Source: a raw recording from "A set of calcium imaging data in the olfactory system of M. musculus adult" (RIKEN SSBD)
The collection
Two-photon GCaMP imaging in living adult mice of olfactory sensory neurons and of mitral/tufted cell dendrites in olfactory bulb glomeruli, under controlled nasal airflow and odor. Series vary airflow rate, odor, dilution, and periodic versus continuous airflow; each movie is one trial.

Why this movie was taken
One trial with ethyl hexanoate 1:100 (inferred from the file label) in a tracheotomized mouse with artificial sniffing, one cycle per 0.6 s (inferred). The cells are mitral/tufted (dendrites in glomeruli, inferred), with GCaMP3, brighter when calcium rises. Exposure lasts 12 s; onset was not recorded and is put at about 55 s from signals in sampled trials of the series. Both panels show the same 346 x 24 µm strip. Top: fluorescence (gray). Bottom: dF/F against the mean of 48-53 s: black no change, red +30%, yellow +80%, white +150% or more, blue -25%, cyan -50%. 293 frames, 0.096 s apart, each the mean of 3 scans, from 48.0 to 75.9 s of an 81 s recording. dF/F is blurred (4 µm), detector offset is not subtracted, motion and bleaching are uncorrected, and the fixed scale can clip. No structure is labelled.

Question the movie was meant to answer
Does fluorescence in this strip change around the odor exposure, and if so where, when and in which direction?

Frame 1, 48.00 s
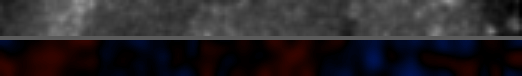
The strip probably crosses the glomerular layer of the olfactory bulb, where mitral and tufted cells spread their apical dendritic tufts to collect input from sensory axons. Each glomerulus generally receives axons from neurons expressing one odorant receptor; their glutamate depolarizes the tufts, and calcium enters through NMDA receptors and voltage-gated channels, brightening GCaMP3. Periglomerular and short-axon cells can counter this by inhibiting sensory terminals and tufts, so an odor may excite some glomeruli and suppress others. Because this mouse breathes through a tracheotomy, the imposed nasal airflow sets when odor reaches the epithelium, and airflow alone can drive some sensory neurons mechanically. The trial asks which dendrites ethyl hexanoate recruits or silences, and whether they follow the 0.6 s sniff cycle.

For now the dendrites appear to be at rest, about 7 s before the estimated odor onset. Resting GCaMP3 fluorescence reveals continuous neuropil with a brighter band and a few bright spots, perhaps denser tufts or processes, and darker gaps that could be vessels or unlabelled cells. Calcium signal departs only weakly from baseline, in small patches both above and below it. That mixture fits photon noise, slight motion or spontaneous and sniff-linked activity, which one frame cannot separate; no glomerulus-sized response stands out.

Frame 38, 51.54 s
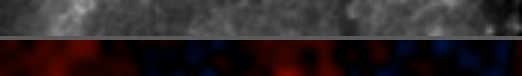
The mitral/tufted dendrites are already following the imposed sniffs, several seconds before the estimated odor onset. In the bright band, GCaMP3 rises and falls by about 10% either side of its mean every 0.6 s, for six cycles in a row; the outer flank swings by about 7% in step with it. The other territories follow more weakly, by roughly 2-4%. The rise seen now and the dip half a second earlier are parts of this cycle, not the start of an odor response, and there is no sustained change.

Each airflow pulse is probably driving sensory axons to release glutamate onto these tufts. In anesthetized and awake mice, sensory neurons and bulb output neurons lock to sniffing without added odor, at least partly because sensory neurons are thought to respond mechanically to airflow (PMC7378796). The band may therefore receive unusually airflow-sensitive axons, though background odor could contribute. Tissue movement is a weak explanation: in-plane shifts locked to the sniff are under 0.1 µm, far too small for this swing, although focus changes cannot be excluded.

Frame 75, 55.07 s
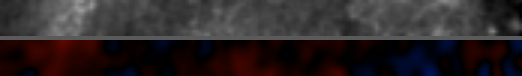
The mitral/tufted dendrites show no odor response yet, although the estimated onset has arrived; they are still driven only by the airflow cycle. If the estimate is right, ethyl hexanoate may still be in transit, or the sensory neurons may not yet have driven enough extra glutamate release to lift GCaMP3 signal. The onset is only approximate, so no latency can be read from this.

The bright band and its flank keep rising about 5-10% above baseline and falling about 8-13% below it every 0.6 s. The dip near 53.4-53.5 s and its recovery are one of these troughs, and the slight gain now is another crest of the same size. The central neuropil and the territory beside the dark margin swing by only a few percent around an unchanged mean, so nothing builds up and no inhibition is developing there. This steady rhythm gives the clean-air reference against which an odor response has to be judged.

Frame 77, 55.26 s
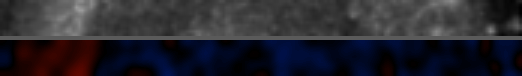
The mitral/tufted tufts of the bright band are probably beginning to take up extra calcium, because they have broken out of their airflow cycle. At 55.17 s the band was sliding down from a crest, as it does every 0.6 s. Instead of sinking to the usual trough, about 9-13% below baseline, GCaMP3 turns upward and reaches about 6% above it. That is small in absolute terms but some 12 percentage points above the level expected at this point of the cycle, well outside the earlier cycle-to-cycle variation. The outer flank departs in the same way by about 7 points.

Ethyl hexanoate may therefore be reaching the sensory neurons of this glomerulus first, or exciting them most strongly. The territory beside the dark margin is at most marginally above its expected level, and the central neuropil and its neighbour are where their rhythm would put them, so their slightly negative values are not evidence of inhibition. The dip just before was the ordinary fall between sniffs. One frame is still little, and a real response should persist and grow.

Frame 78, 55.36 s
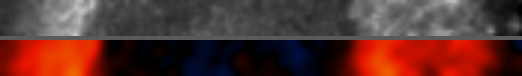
Mitral/tufted dendrites in two separate territories are now clearly taking up calcium, the first response large enough to stand out by eye. Within about 0.1 s, GCaMP3 rises to roughly 25-40% above baseline in the bright band with its outer flank, and to about 30% in the neuropil beside the dark margin. Each territory is about 60-100 µm wide, as expected of a glomerulus, and processes in the second now stand out in place. Tissue movement would not brighten two distant regions this way.

Ethyl hexanoate has probably reached sensory neurons feeding both glomeruli in the same sniff, and their glutamate release is depolarizing the tufts. Airflow alone is an unlikely cause, since the sniffs before this lifted the band by only about 10% and the second territory by about 4%. The neuropil between stays near baseline, so the drive is confined to particular glomeruli; its slight dips do not establish inhibition.

The band's departure from its airflow cycle one frame before was probably the true start, so it leads the second territory by about 0.1 s.

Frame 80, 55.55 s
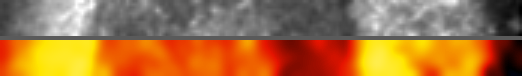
The mitral/tufted dendrites are still loading calcium, and the response has spread to tufts that were silent at first. In the two early territories GCaMP3 climbs steadily, to about 80-100% above baseline in the bright band and the nearer part of the second territory, so sensory input probably continues, although slow GCaMP3 kinetics would also prolong the rise.

The central neuropil beside the bright band follows about 0.1 s later, reaching roughly 40-50%. Fine processes emerge within it and a sharp step remains at the band's edge, so this is probably its own dendrites responding rather than only scattered light. They may belong to one or more glomeruli whose receptors bind ethyl hexanoate less strongly; slower recruitment through local circuits is also possible. The tissue before the second territory rises last and least, perhaps a border between glomeruli, while the dark margin barely changes.

The drive is therefore not confined to two glomeruli as I said earlier, and the central dips were not lasting inhibition.

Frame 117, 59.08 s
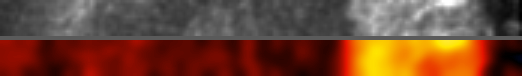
The mitral/tufted dendrites have split into transient and sustained responders while the 12 s exposure is probably still under way, and most of them fire with each sniff. In the bright band, GCaMP3 holds a plateau of roughly 110-125% above baseline from 55.8 to 56.5 s, then falls to about 12%. The central neuropil responds in 0.6 s bursts, strongest at the second sniff (about 80-85% near 56.3 s), and shrinks to 10-20%. The second territory also pulses: its mean swings between about 80% and 50% at first, later between about 60% and 30-35%, with one process staying especially bright.

This persistence shows that odor drive has not simply ended. The transient glomeruli are probably losing input as their sensory neurons adapt, or as periglomerular circuits suppress transmitter release and tuft excitation; fluorescence cannot separate these causes. The band's nearly smooth plateau suggests that its calcium hardly clears between early sniffs.

The tissue before the second territory bursts to about 45% near 56.3 s and again near 57.4 s, when its neighbours are already weakening, then drops to 5-15%. Its separate timing, glomerulus-like width and sharp edge suggest another glomerulus, perhaps cut off by inhibition, rather than the border I proposed earlier.

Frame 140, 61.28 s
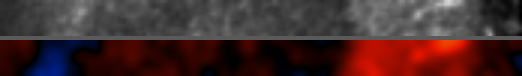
The mitral/tufted dendrites of the bright band have lost their excitation while the second territory is still driven by every sniff. From 59.75 s the band's GCaMP3 signal slips below its baseline mean and by 60.3-61.2 s lies about 3-10% down. That baseline included the calcium bursts of each clean-air sniff, and the band is now no lower than the troughs between them. The plainest reading is that its usual airflow-driven bursts have nearly vanished. Adaptation of its sensory axons could cause this, as could inhibition of their release or of the tufts. In other mice, below-baseline calcium in mitral/tufted cells nearly always came with reduced glutamate signal (PMC8059884), which favors lost input. Bleaching would not single out the band. Its outer flank settles near baseline.

The second territory swings between about 55% and 25% above baseline each 0.6 s, so each sniff probably delivers a fresh burst of sensory input, with calcium falling between. The central neuropil follows with bursts about 0.1 s later, reaching only 10-15%, which suggests weaker or slower drive.

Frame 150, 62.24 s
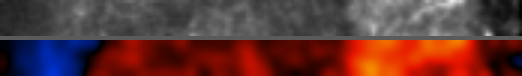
The second territory's mitral/tufted dendrites are still being driven sniff by sniff. Calcium rises within about 0.2 s, taking mean GCaMP3 from roughly 22% to 49% above baseline by 61.47 s. It then falls to about 20% by 61.85 s and climbs again to 45% by 62.05 s, 0.6 s after the previous rise. Each nasal airflow pulse probably triggers fresh glutamate release, and more than half of the peak signal clears between bursts. Its processes keep their positions, so tissue movement is a weaker explanation.

Suppression of the bright band deepens slightly, to about 5-14% below baseline, and begins to take in the outer flank. It now carries a small rhythm of its own, roughly opposite to its neighbour's: the band is lowest just after each burst of the second territory and recovers by 5-8 percentage points between bursts. That could mean inhibition timed by the sniff on top of a lasting loss of input, but a shifted residual input would look similar. The central neuropil swings from about 5% to 14% about 0.1 s after the second territory, so it too follows the sniffs.

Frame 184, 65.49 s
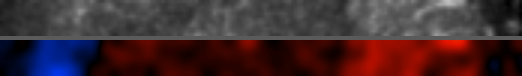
The second territory's mitral/tufted dendrites are still driven by every sniff, with little further decline. Mean GCaMP3 crests fall only from about 50% to 44% above baseline, while the troughs stay near 17-20%, reached also at 64.91 and 65.49 s. The low value now is therefore the ordinary pause between bursts, not the end of the odor response. Adaptation or growing inhibition can have trimmed the drive only slightly.

Suppression of the bright band deepens to about 15-18% below baseline by 63.4 s and holds, with the flank about 5-8% down. The band is now below even its clean-air troughs, so more than the loss of airflow-driven bursts is probably involved: ongoing transmitter release may be reduced, or the tufts inhibited. A ripple of a few percent persists, lowest just after the second territory's crests, so lasting suppression carries a weak sniff-timed component.

The central neuropil and the tissue before the second territory keep bursting weakly with each sniff, about 0.1 s after the second territory. One central burst, near 64.6 s, reaches 17-24%, so this input fluctuates between sniffs rather than sagging.

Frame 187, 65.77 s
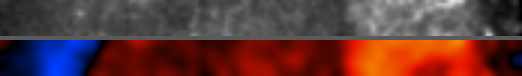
The second territory's mitral/tufted dendrites have just taken up a fresh burst of calcium, showing that their odor drive is still active. Mean GCaMP3 climbs from roughly 17% to 45% above baseline by 65.68 s, then begins to fall. This rise starts about 4.2 s after the one at 61.28 s, seven 0.6 s cycles, so it probably follows another sniff delivering ethyl hexanoate to the sensory neurons. The step is as large as then, so each sniff's input seems nearly intact although less calcium is carried over between sniffs. One small patch in the far part rises much less, perhaps a less responsive process or cell.

The bright band sinks further during this burst, from about 13% to 19% below baseline, as it has just after earlier bursts. Its suppression is therefore mostly sustained but includes a sniff-timed part. The central neuropil and the tissue before the second territory start to rise only at the end, about 0.1 s after the second territory. The same lag accompanied earlier sniffs, so weak, delayed input is likely, though slower tuft recruitment could give it too.

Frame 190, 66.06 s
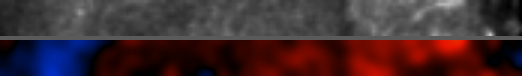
The second territory's mitral/tufted dendrites are clearing the calcium from the last burst, completing a sniff cycle seen from trough to trough. Mean GCaMP3 falls stepwise from about 40% to 15% above baseline within 0.3 s, returning to the 65.49 s level one 0.6 s cycle later. Glutamate release has probably paused between odor pulses while pumps and exchangers remove calcium, perhaps helped by feedback inhibition; the fluorescence also includes GCaMP3's own decay. The bright process stays highest, near 30%, so clearance or residual input differs among dendrites.

The tissue before the second territory peaks at about 20% at 65.87 s, one frame into its neighbour's fall, then fades to 11%. This is more than twice its clean-air swing, and its later peak cannot be light scattered from the already dimming neighbour. It probably belongs to a weakly driven glomerulus with delayed input.

The bright band eases from about 19% to 12% below baseline as the second territory dims, the recovering half of its small opposite rhythm, while its suppression still outlasts the sniff.

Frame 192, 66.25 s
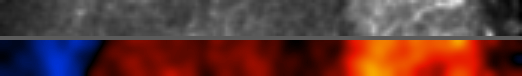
The second territory's mitral/tufted dendrites are loading calcium again, the next sniff-sized burst in the series. Mean GCaMP3 climbs from about 15% to 42% above baseline within 0.2 s, starting about 0.6 s after the previous rise. Ethyl hexanoate is therefore probably still reaching the sensory neurons with each nasal airflow pulse, and this burst is about as strong as the last.

The near side rises first, with parts reaching about 40% while the lower far part is still near 20%; most of the territory joins 0.1 s later. The near-side tufts may receive earlier or stronger input, or the far part may belong to dendrites with a higher threshold or even a neighbouring glomerulus.

The central neuropil climbs from about 5% to 14%, still rising, while the tissue beside the second territory is in its own trough. This matches their usual order, central dendrites first and the bordering tissue last, so the two probably have different delays within the sniff. The bright band slips from about 12% to 15% below baseline, again moving opposite to the second territory.

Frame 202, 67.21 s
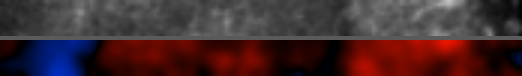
The second territory's mitral/tufted dendrites finish one sniff burst, fire another and are clearing it, so odor drive probably lasts until about 67 s, close to the estimated end of exposure. Mean GCaMP3 sinks from just above 40% to about 16% above baseline by 66.63 s, returns to about 41% by 66.92 s, then falls to 16% again. This last fall fits another trough, so it does not yet show that odor has ended; a missing next crest would.

The weakly responding patch in the far part stays low in the same place at both crests, favoring a less responsive cell or process over merely late input.

The central neuropil fades at the first trough and recovers about 0.1 s after the territory does, as in earlier sniffs. The bright band remains suppressed, about 18% below baseline just after the crests and 12-13% at the troughs. Repetition over many cycles makes a small sniff-timed component likely, and in-plane movement is too slight to produce it; whether it reflects timed inhibition or a shifted weak input stays open.

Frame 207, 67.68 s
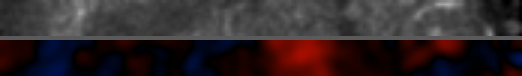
The mitral/tufted dendrites are probably losing their odor drive, because the second territory misses the crest expected near 67.5 s. Its mean GCaMP3 signal hovers around 10-15% above baseline when a burst should lift it to about 40%, then sinks almost to rest by 67.68 s, leaving mainly the bright process raised. Odor-driven glutamate release has probably stopped, close to the estimated end of exposure, and calcium is clearing without being replenished. The central neuropil loses its weak elevation too.

The bright band's suppression eases from about 12% to 3% below baseline, as expected if odor-driven inhibition or receptor adaptation is lifting.

The tissue before the second territory still bursts, from near rest to about 15% within 0.2 s across a glomerulus-like width. The burst comes at its usual point in the sniff and is no larger than several during the exposure, so it looks like continued sniff-timed input rather than a response to odor offset. Residual odor or airflow could supply it, perhaps with inhibition lifting. Because its neighbour is dimming, scattered light cannot explain the rise.

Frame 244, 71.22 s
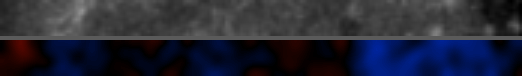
The mitral/tufted dendrites have entered a post-odor phase, with the second territory passing from excitation into suppression. Its GCaMP3 signal drops from near rest to about 10% below baseline by 68.26 s and stays 10-14% down for the next three seconds, and even the bright process fades below rest. Earlier odor troughs never went below baseline, and clean-air troughs reached only about 5% below. Its former airflow rhythm is almost absent, so these tufts have probably lost both ongoing and airflow-driven input. Adapted sensory axons, lingering inhibition or an afterhyperpolarization could each explain it; bleaching would not act so abruptly or stop at the territory's sharp edge.

The tissue beside it keeps firing with the sniffs: further bursts of about 10-14% come near 68.3, 68.9 and 69.5 s, then they fade almost to rest. Such timing argues against a single rebound and for airflow or lingering odor still driving this glomerulus for about 2 s.

The bright band has recovered to a mean only a few percent below baseline. From about 70.9 s it again swings by roughly 5% either side within one sniff, as airflow drive perhaps returns.

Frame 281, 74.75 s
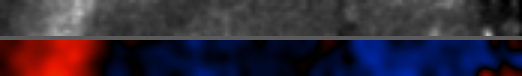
The bright band's mitral/tufted dendrites pass into a delayed excitation, about 4-5 s after odor drive ended, and it arrives as growing sniff-by-sniff bursts. GCaMP3 crests reach about 12% above baseline near 71.6 s, 19% near 72.2 s, 30% near 72.75 s and 35% near 73.4 s, then 33% and 29%; the troughs climb too, to about 16-20%. The outer flank pulses in step, more weakly.

Airflow pulses are therefore probably driving this glomerulus again, as before the odor, and a pure rebound would not follow the sniffs. The raised mean needs something extra, such as recovered sensory neurons sensing residual odor, or reduced inhibition. The crests fall about 0.2 s earlier in the sniff cycle than before exposure, so the drive is not simply restored.

The rise fills band and flank and stops at the sharp edge seen during odor onset, favoring a single glomerulus. Tissue shifts by about 0.7 µm from 73.5 s, but the band was already raised.

The second territory stays about 10-14% below baseline, so recovery is glomerulus-specific. The central neuropil remains near or slightly below rest.

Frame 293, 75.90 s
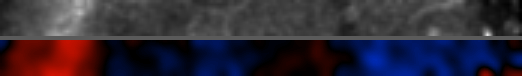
The bright band's mitral/tufted dendrites keep their delayed excitation to the end of the movie, still pulsing with the sniffs but weakening a little. GCaMP3 falls from about 26% to 13% above baseline by 74.94 s, recovers to 23%, sinks to 9% at 75.52 s and returns to about 20-25%. These lows continue the 0.6 s series of the preceding bursts and span band and flank together, as shared input to one glomerulus would. Airflow drove this glomerulus before the odor, so it is probably doing so again; residual odor may add to it, which makes pure rebound firing unlikely. The observed in-plane movement is too small to produce such swings, although focus changes cannot be excluded.

The second territory stays about 10% below baseline, with a ripple of only a percent or two, so its suppression outlasts the estimated exposure by more than 8 s and recovery remains glomerulus-specific. The tissue before it swings by a few percent around rest, much as it did in clean air before the odor, while the central neuropil stays slightly below baseline.

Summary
Mitral/tufted dendrites in olfactory bulb glomeruli receive glutamate from sensory axons, and GCaMP3 reports the resulting calcium, while local interneurons can restrain both partners. Before the odor these dendrites already followed the 0.6 s airflow cycle, by about 10% either side of baseline in the bright band and 2-4% in most other territories. The band broke out of this cycle at 55.26 s; at 55.36 s it and the second territory gained calcium clearly, probably as ethyl hexanoate reached their sensory neurons, and the central neuropil followed about 0.1 s later. The band held 110-125% until 56.5 s, faded, fell below its baseline mean near 59.8 s and reached 15-20% down. The second territory fired with every sniff, 20 bursts in all, until a crest failed near 67.5 s. It then fell 10-14% below baseline and stayed there. The bright band recovered and from about 71.5 s gave growing sniff-timed bursts to the end.

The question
Fluorescence clearly changes, in both directions. The first departure is at 55.26 s in the band and its flank, joined at 55.36 s by the second territory and at 55.45-55.55 s by the central neuropil. At 65.49 and 67.21 s the band is suppressed while the second territory remains raised. By 71.22 s the second territory is suppressed, and at 75.90 s the band is raised again. Two other trials of the same strip repeat the onset in both territories, the band's reversal and the second territory's later suppression, and 20 sniff bursts match a 12 s exposure, so the odor is probably the cause. Onset is still estimated, no clean-air trial was compared, small late decreases could include drift or bleaching, and glomerular borders are inferred.

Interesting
1. The bright band's excitation reverses to suppression while its neighbour stays driven. Its airflow-driven bursts shrink, and it ends below its clean-air troughs, so lost input and inhibition may both act. In other mice, suppressed mitral/tufted calcium was usually accompanied by reduced glutamate signal (PMC8059884). The reversal is clear, its cause uncertain. Imaging glutamate release in the same glomerulus, with GABA receptors blocked locally, would separate the two.

2. Airflow alone drives the band before the odor, and the rhythm returns after it, with crests about 0.2 s earlier in the sniff cycle. During exposure a small ripple runs roughly opposite to the second territory. The two other trials also show the return of the rhythm and its earlier timing, but not the strongly raised mean. Stopping the airflow, changing the sniff period and recording flow and odor concentration would test for mechanical drive, timed inhibition and residual odor.

3. The tissue before the second territory keeps its own timing: it bursts to about 45% at 56.3 and 57.4 s, drops, and still fires 10-15% bursts at about four sniffs after the others lose odor drive. The other trials also show late bursts and this brief persistence. It may be a separate, weakly driven glomerulus; its continued input, rather than a single off response, seems likely, but whether odor or airflow supplies it is unknown. Varied exposure lengths would test it.

